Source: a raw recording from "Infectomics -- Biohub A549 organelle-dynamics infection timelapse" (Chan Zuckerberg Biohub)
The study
Live A549 human lung adenocarcinoma cells carrying a fluorescent organelle reporter and a viral-infection sensor are imaged over time on Mantis, a combined label-free and light-sheet microscope. With this marker, uninfected cells (well A2) and cells given Zika virus at MOI 5 (well B2) were filmed, 9 fields each.

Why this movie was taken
It is one uninfected control field (no virus or vehicle) from a systematic collection, not chosen for what it shows. Top panel: fluorescence, green = TOMM20 (mitochondria), magenta = mCherry infection sensor. From general knowledge, not the record, such sensors are anchored in the endoplasmic reticulum and move into the nucleus when cut by viral protease. Bottom panel: label-free phase of the same field, one plane. 55 frames, 30 min apart, from 3 to 30 h after the other wells were infected (taking the archive's time as the first frame); 0.186 µm per pixel. Fluorescence is a projection that may not span the whole cell depth, shown with gamma 0.7 and fixed contrast; the brightest parts can saturate. Bleaching, drift and focus are uncorrected. Fields of one well can overlap.

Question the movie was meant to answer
Without virus, how do the mitochondria, the sensor signal and the cells' appearance behave over this period, as a comparison for infected wells?

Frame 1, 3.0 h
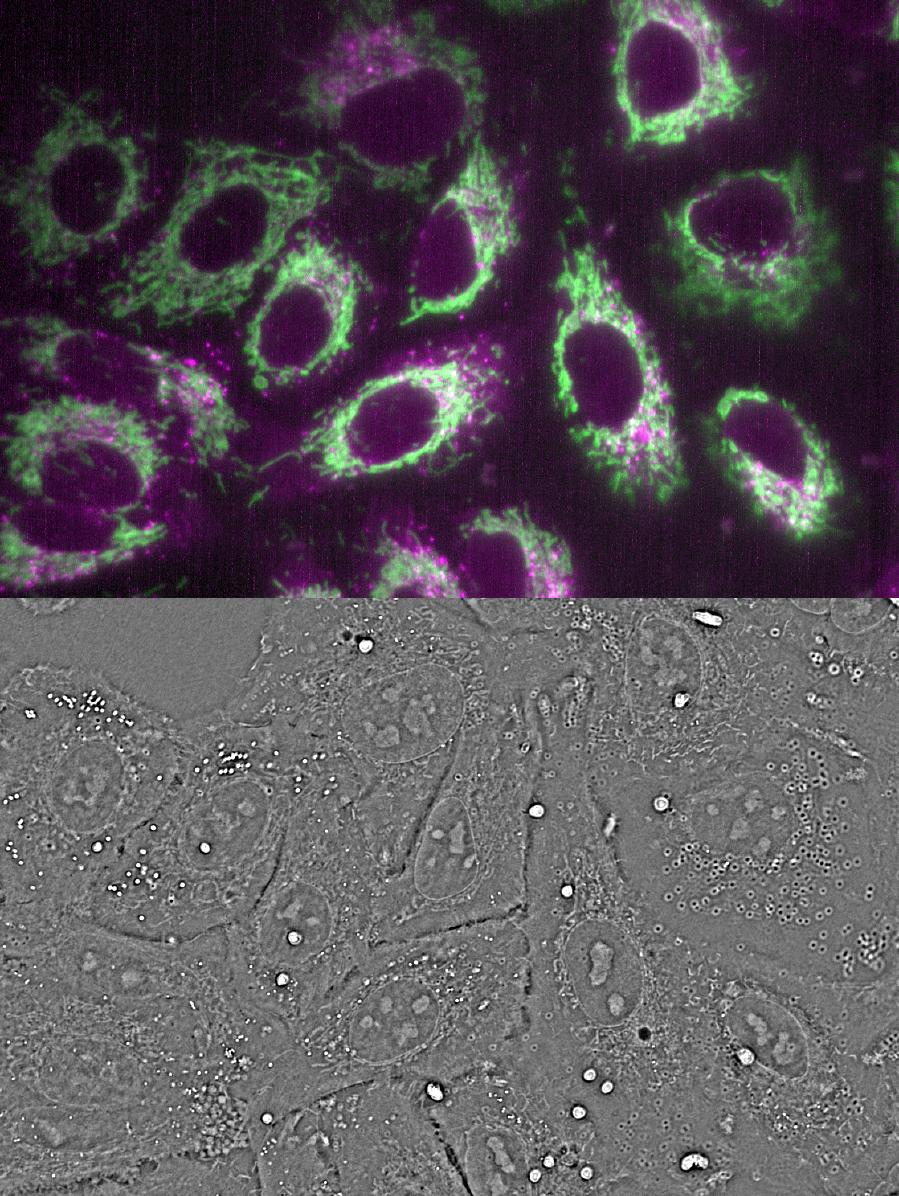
These A549 cells, derived from a lung adenocarcinoma, form a nearly closed epithelial sheet with one cell-free gap, and all of those clearly seen are in interphase: phase shows intact oval nuclei with several prominent nucleoli, the sites of ribosome production. TOMM20, a receptor of the import complex in the mitochondrial outer membrane, outlines mitochondria as threads and short rods packed around each nucleus. They are often massed on one side, probably where microtubules converge, and sparser toward the cell edge. Mitochondria continually fuse, divide and travel on microtubules, so this shape is a balance that stress or infection could shift.

The mCherry sensor should stay on ER membranes until a viral protease frees it to enter the nucleus. Here its strongest signal is in puncta among the perinuclear mitochondria, with a weak, even nuclear haze. Without virus, that haze is a baseline, perhaps from uncleaved leakage or out-of-focus light, and not evidence of infection. The puncta are probably lysosomes, since mCherry resists acid and degradation, though sensor aggregates are possible. Refractile granules, probably lipid droplets or other vesicles, crowd some cells' cytoplasm.

The control asks how much mitochondrial form, sensor location and cell number change through growth, division and imaging alone.

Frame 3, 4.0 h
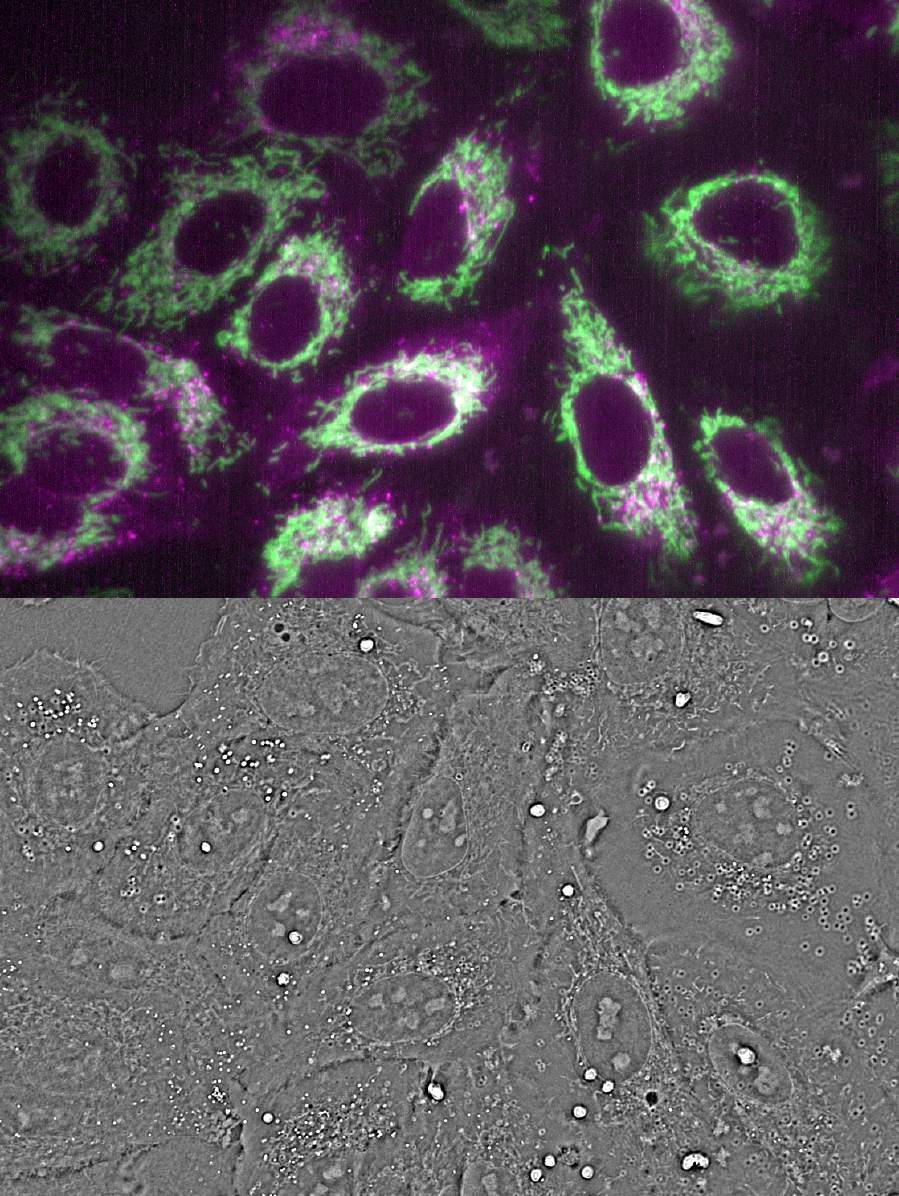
The cells are crawling and shifting against one another, as A549 sheets do with free space nearby. Debris on the substrate stays put, so this is real movement, not stage drift. The cell beside the gap carries its nucleus about 16 µm toward the open space in an hour, and the gap narrows. The long central cell shifts its nucleus the opposite way and keeps a tapering extension filled with mitochondria, probably a trailing tail. Another cell glides in from below.

Mitochondria travel with each nucleus and remain threads and rods, so migration rearranges the network without fragmenting it. In the large, flat cell on the right, they change from a one-sided mass to a more even ring, while its refractile granules gather inward. Net transport toward the microtubule centre could explain both, as could cell reshaping.

The sensor remains in puncta, with more diffuse signal in the middle cell's periphery, probably ER. Nuclear haze stays low, and no cell divides.

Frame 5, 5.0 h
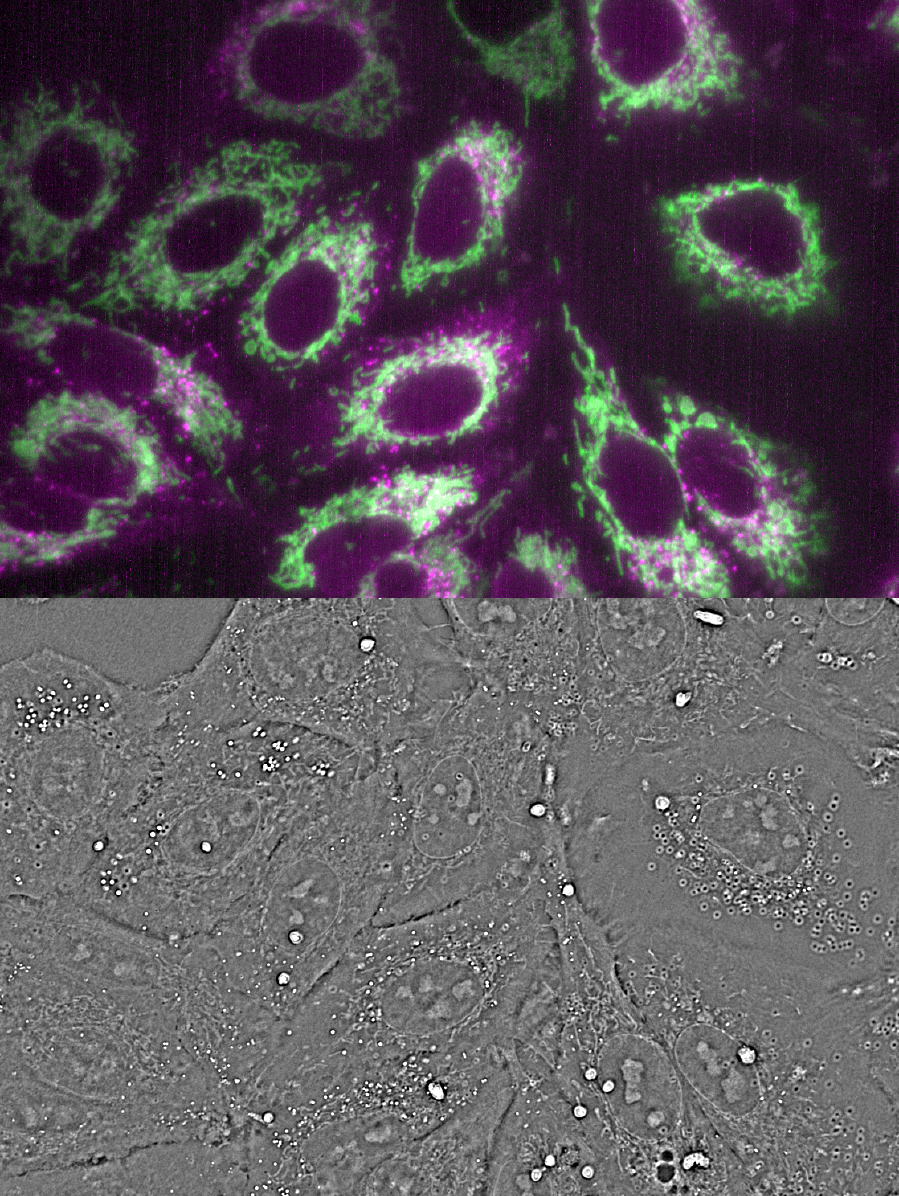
The cells keep crawling, and the long central cell now looks more clearly like a migrating cell with a trailing tail. Its nucleus advances about 10 µm away from the tapering end, where a broad wedge of mitochondria thins to a narrow strand. Most of its mitochondria and sensor puncta now mass ahead of the nucleus. Probably the rear is retracting slowly while microtubule motors and cytoplasmic flow carry organelles forward.

Its right-hand neighbour closes in until the two nuclei almost touch. In that neighbour, a few mitochondria at one end become large, rounded bodies while the rest stay filamentous. Local swelling or rounding is likely, perhaps from calcium, oxidative or light stress, though the frames cannot identify the cause. Without virus, this means isolated round mitochondria cannot by themselves indicate infection.

In the large flat cell, mitochondria tighten around the nucleus. Nuclear sensor haze stays low, and no cell divides or dies.

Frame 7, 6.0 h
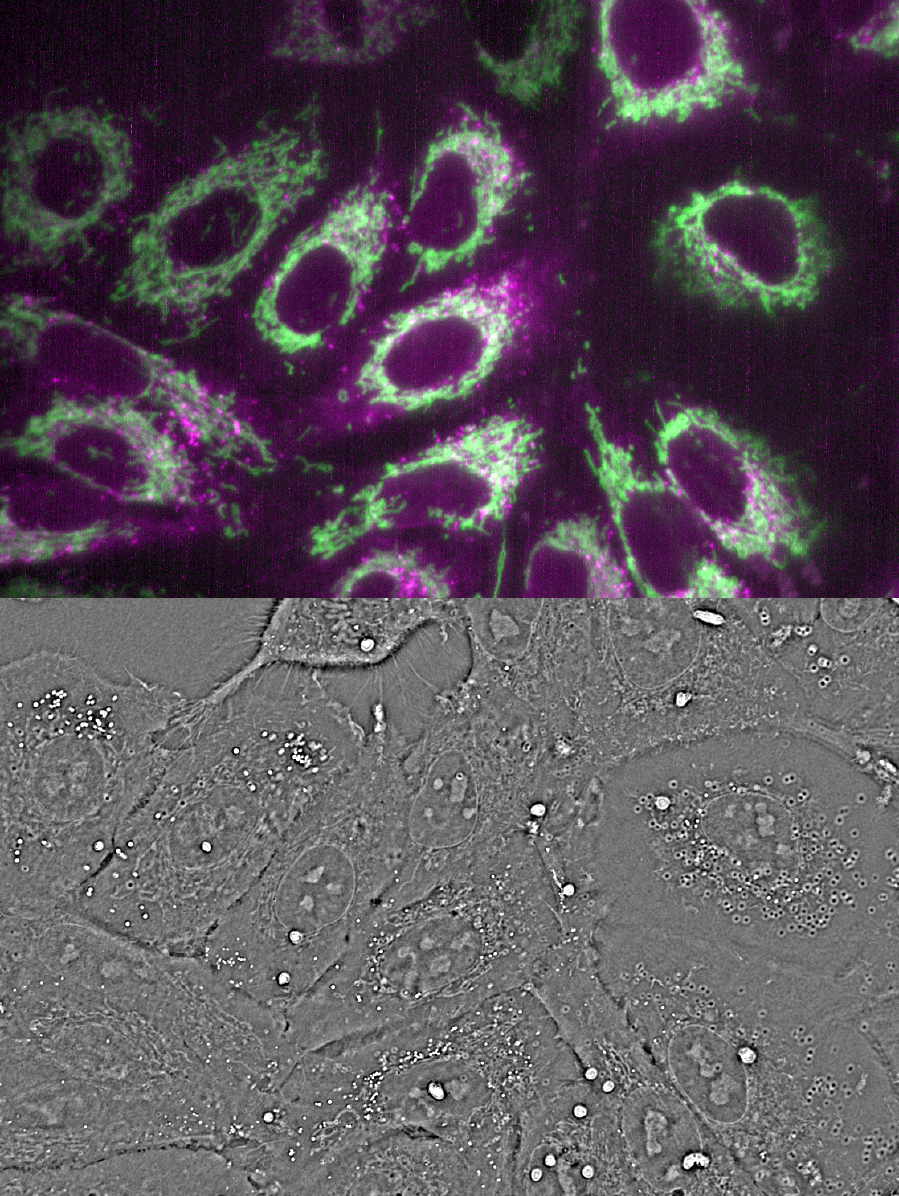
The sheet is loosening as cells pull apart. Between 5.5 and 6.0 h, the cell at the upper edge withdraws from its neighbours: its nucleus has been moving away, and now its rear forms a sharp concave edge with fine retraction fibres across newly exposed space and a tether at one corner. Probably, actomyosin contraction outpaced release of the remaining adhesions, leaving membrane strands anchored to the substrate.

The long central cell's tail retracts too. Its mitochondrial tip shortens by about 15 µm while its nucleus advances about 10 µm, supporting the trailing-tail reading. The cell below the middle one also advances, with mitochondria both ahead of and behind its nucleus.

The rounded mitochondria in the right-hand neighbour dwindle by 5.5 h, and by 6.0 h that end mostly holds thick threads. Reversible rounding followed by reshaping or fusion is likely, though they could have moved out of view.

Nuclear sensor haze stays low, and no cell divides or visibly dies.

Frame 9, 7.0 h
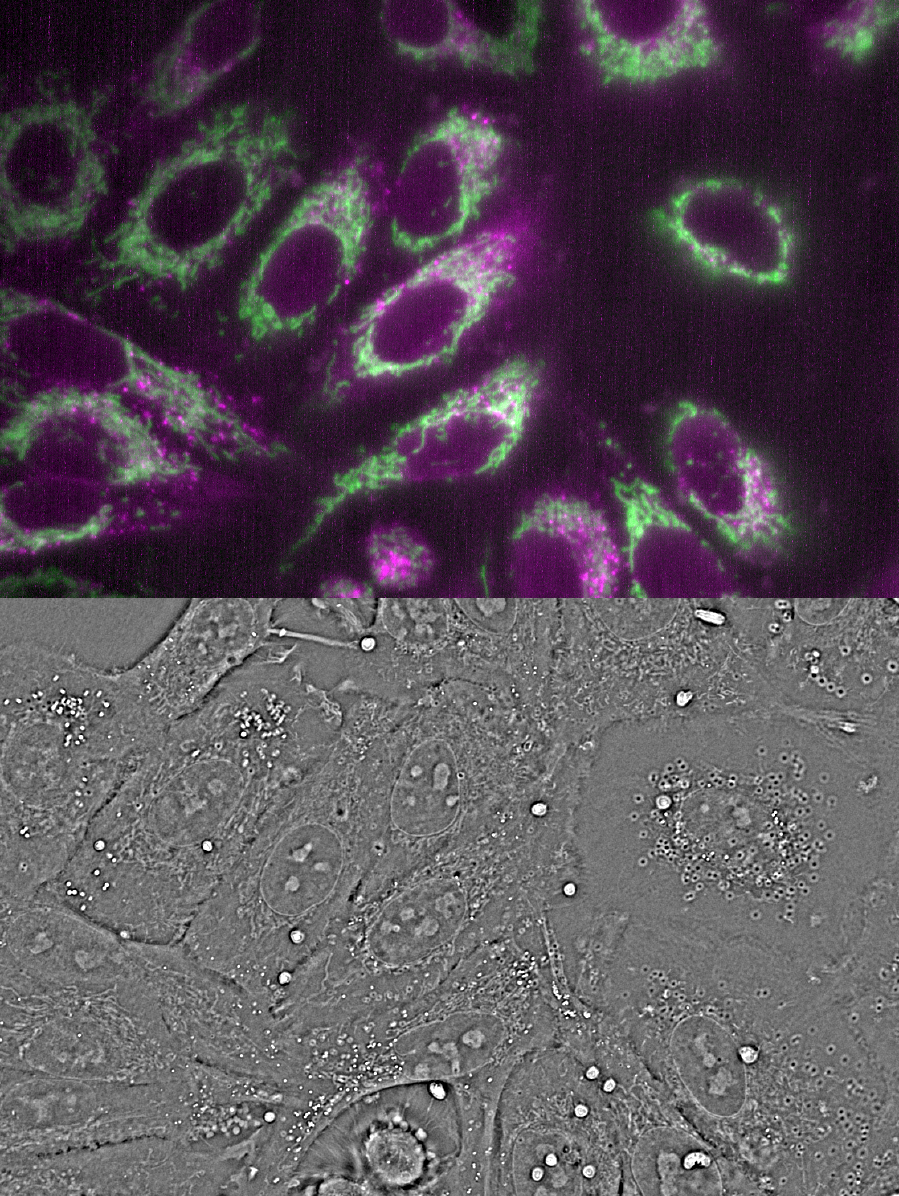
One cell at the lower edge divides, the first such event here. At 6.5 h it is still broad, but its centre is already dark with puncta crowded around it, and phase shows no clear nuclear outline there, so its nuclear envelope has probably broken down. By 7.0 h phase shows a round, knobbly body about 11 µm across amid fine retraction fibres, with sensor and mitochondria compacted inside. A second small body beside it, cut off by the field edge, with its own mitochondria and puncta, is probably its sister late in division; the knobs are probably the surface blebs that contracting, dividing cells often form.

The loosening noted at 6.0 h was local and brief: the exposed space is largely covered by 6.5 h, while the upper cell carries its nucleus about 20 µm toward the original gap and other cells move in behind.

The long central cell's tail shortens further, leaving small TOMM20-positive pieces, probably in a thin remnant. The cell beneath the middle one stretches its mitochondria into a tapering tail. In the large flat cell they shrink to a thin perinuclear ring, but TOMM20 dims across the whole field at 7.0 h, so a change in the imaged depth probably contributes. Elsewhere, nuclear sensor haze stays low.

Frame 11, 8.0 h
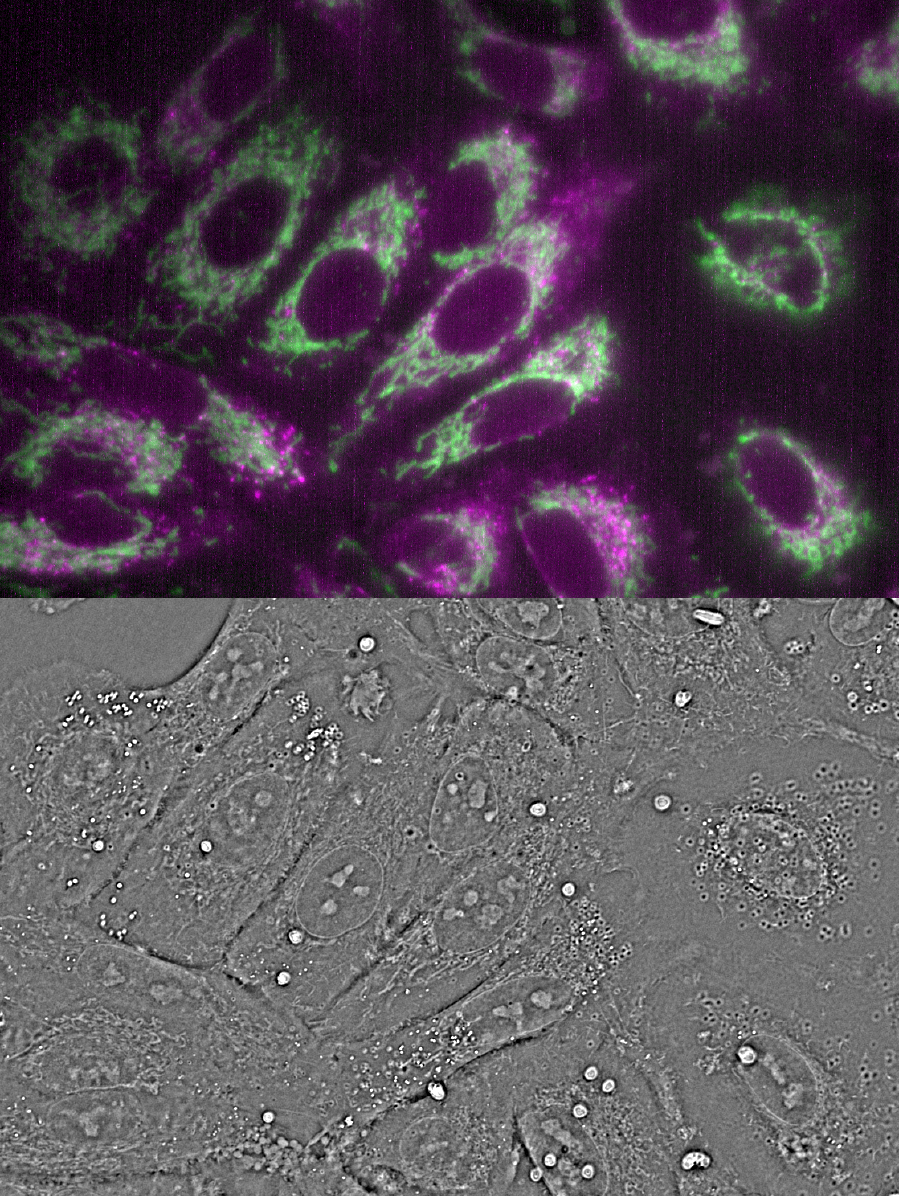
The daughter at the lower edge readheres and flattens. By 7.5 h its mitochondria and sensor puncta encircle a compact nucleus, while phase briefly shows a second compact body between it and the field edge, where its sister should lie. By 8.0 h the daughter is a flat, intact cell with most mitochondria on one side, probably rebuilding its interphase cytoskeleton.

The sheet moves largely together: most central nuclei travel 8–12 µm the same way past stationary debris, probably coupled by cell contacts. The cell beneath the middle one retracts its tail quickly, withdrawing the mitochondrial tip by over 20 µm and briefly leaving a TOMM20-positive piece behind at 7.5 h. The middle cell now stretches its own mitochondria rearward, while diffuse sensor signal, probably ER, extends ahead.

In the large flat cell, mitochondria reappear over the nucleus within half an hour, so the earlier thin ring was probably partly incomplete depth coverage rather than mitochondrial loss. Nuclear sensor haze stays low.

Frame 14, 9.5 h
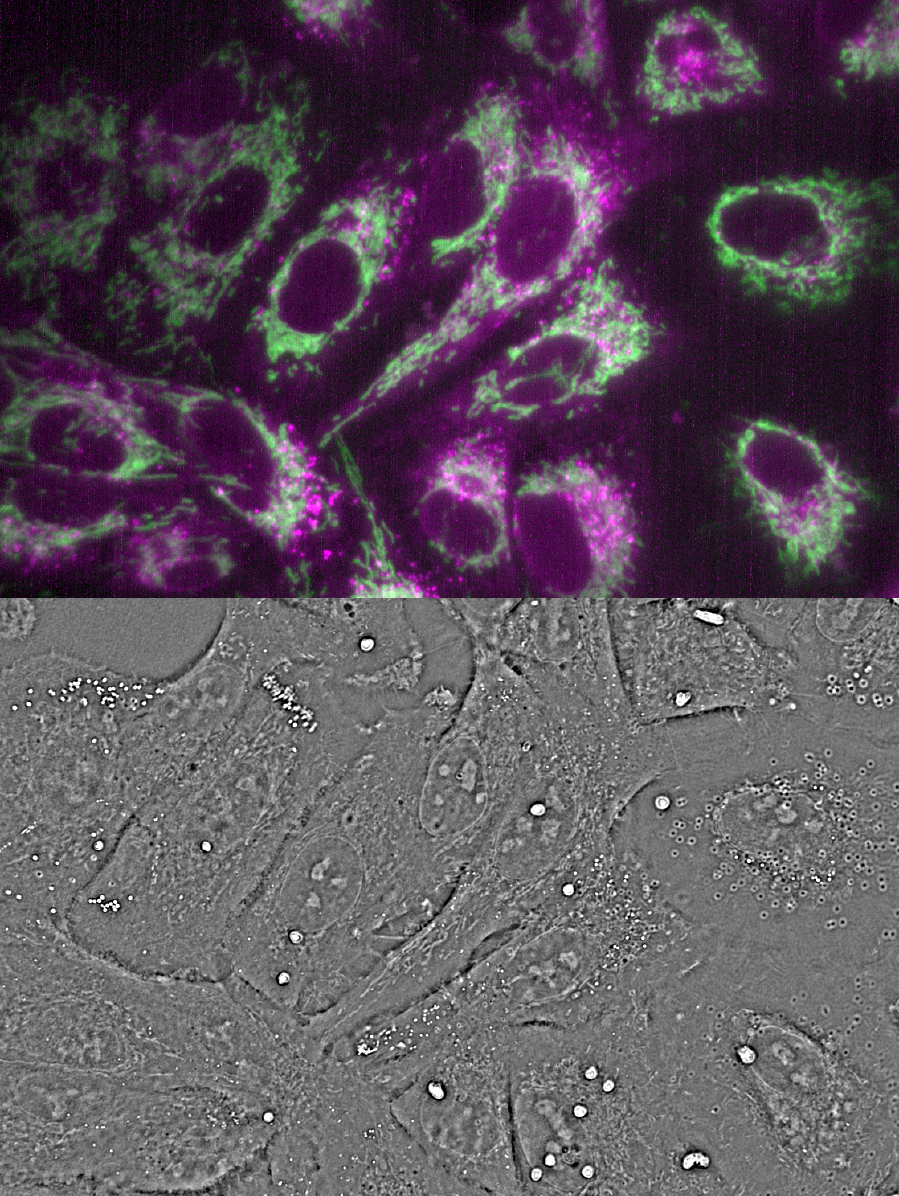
The middle cell is now polarised for migration. Its nucleus advances about 18 µm while its rear stays anchored, so mitochondria stretch into a narrow, aligned strand, probably along tail microtubules. The cell beneath it is further along the same cycle: its tail holds until 8.5 h, then snaps back by 9.0 h, when rear adhesions probably give way. Between 9.0 and 9.5 h a slender bundle of mitochondria, in a process of a cell mostly below the field, reaches this junction; whether it leads or trails that cell is not yet clear.

The upper right cell probably divides. At 8.5 h it is spread around a large nucleus. By 9.0 h it is compact on a fringe of retraction fibres, its mitochondria are short scattered pieces, and sensor puncta cluster at the field edge. By 9.5 h a smaller, flattening cell has a dark compartment only about 7 µm across, with puncta gathered beside it, and no nuclear outline yet in phase. Its sister would lie beyond the field, so a brief retraction of one cell is not fully excluded.

In the large flat cell, mitochondria clear from over the nucleus and mass to one side, still filamentous. Nuclear sensor haze shows no consistent rise, so uninfected cells undergo marked shape changes without an infection-like signal.

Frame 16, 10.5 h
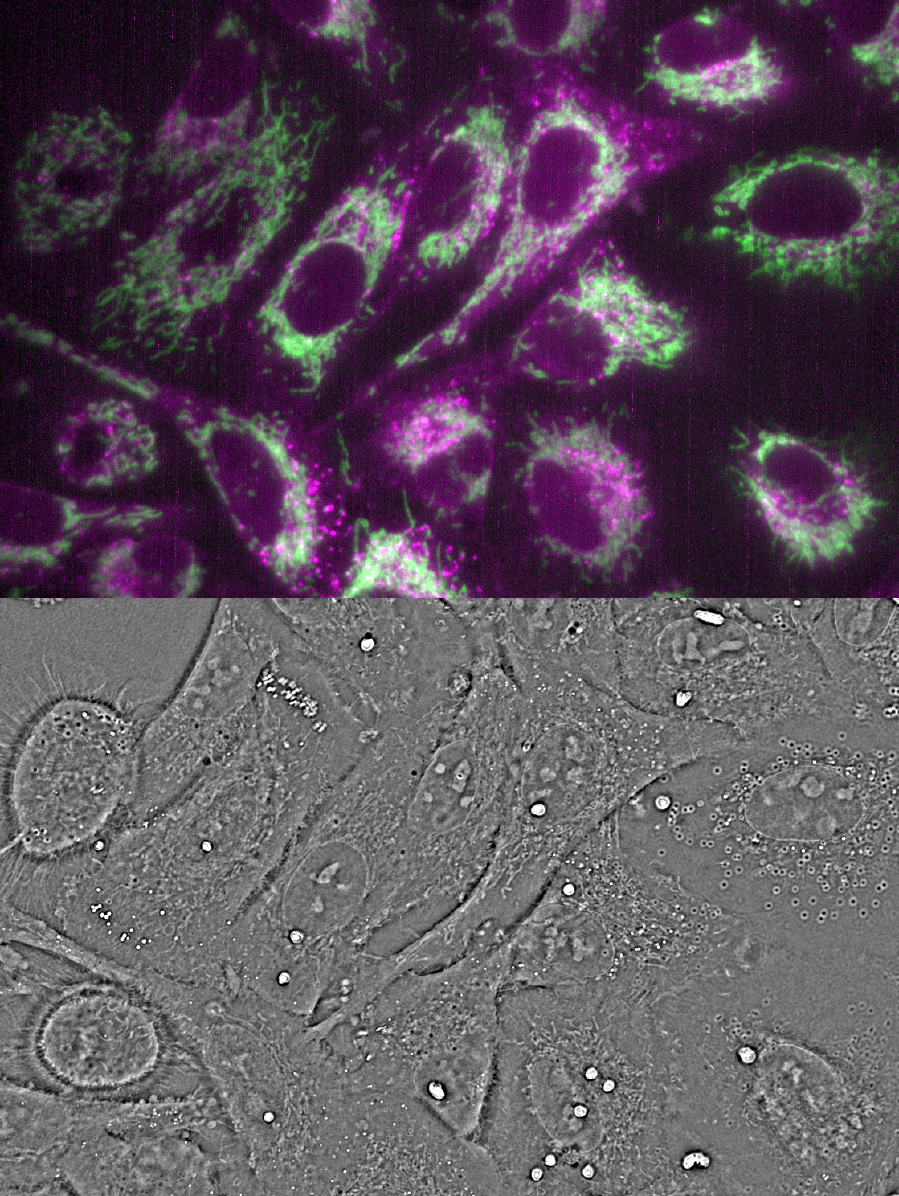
Two neighbouring cells on the left round up almost together, probably entering mitosis. At 10.0 h both are still spread; by 10.5 h phase shows domed bodies roughly 15–25 µm across, ringed by retraction fibres that would keep them tethered to the substrate. Neither shows a clear nuclear outline or nucleoli. Their mitochondria now lie as short pieces around a darker centre, consistent with mitotic fission and exclusion by chromosomes or spindle, although chromosomes are not labelled and rounding also foreshortens threads. Division or respreading should decide.

The middle cell releases its tail: its mitochondrial tip withdraws over 15 µm while its nucleus advances about 11 µm, leaving small TOMM20-positive pieces behind. The slender process from below also withdraws its mitochondria as that cell's body enters the field, so it is probably a trailing tail.

The upper right cell now rebuilds a nucleus: the 7 µm compartment seen at 9.5 h is a nucleus about 15 µm wide with nucleoli by 10.0 h and wider still by 10.5 h, with mitochondria massed on one side. This fast nuclear growth supports a division whose sister is out of view. Nuclear sensor haze stays low.

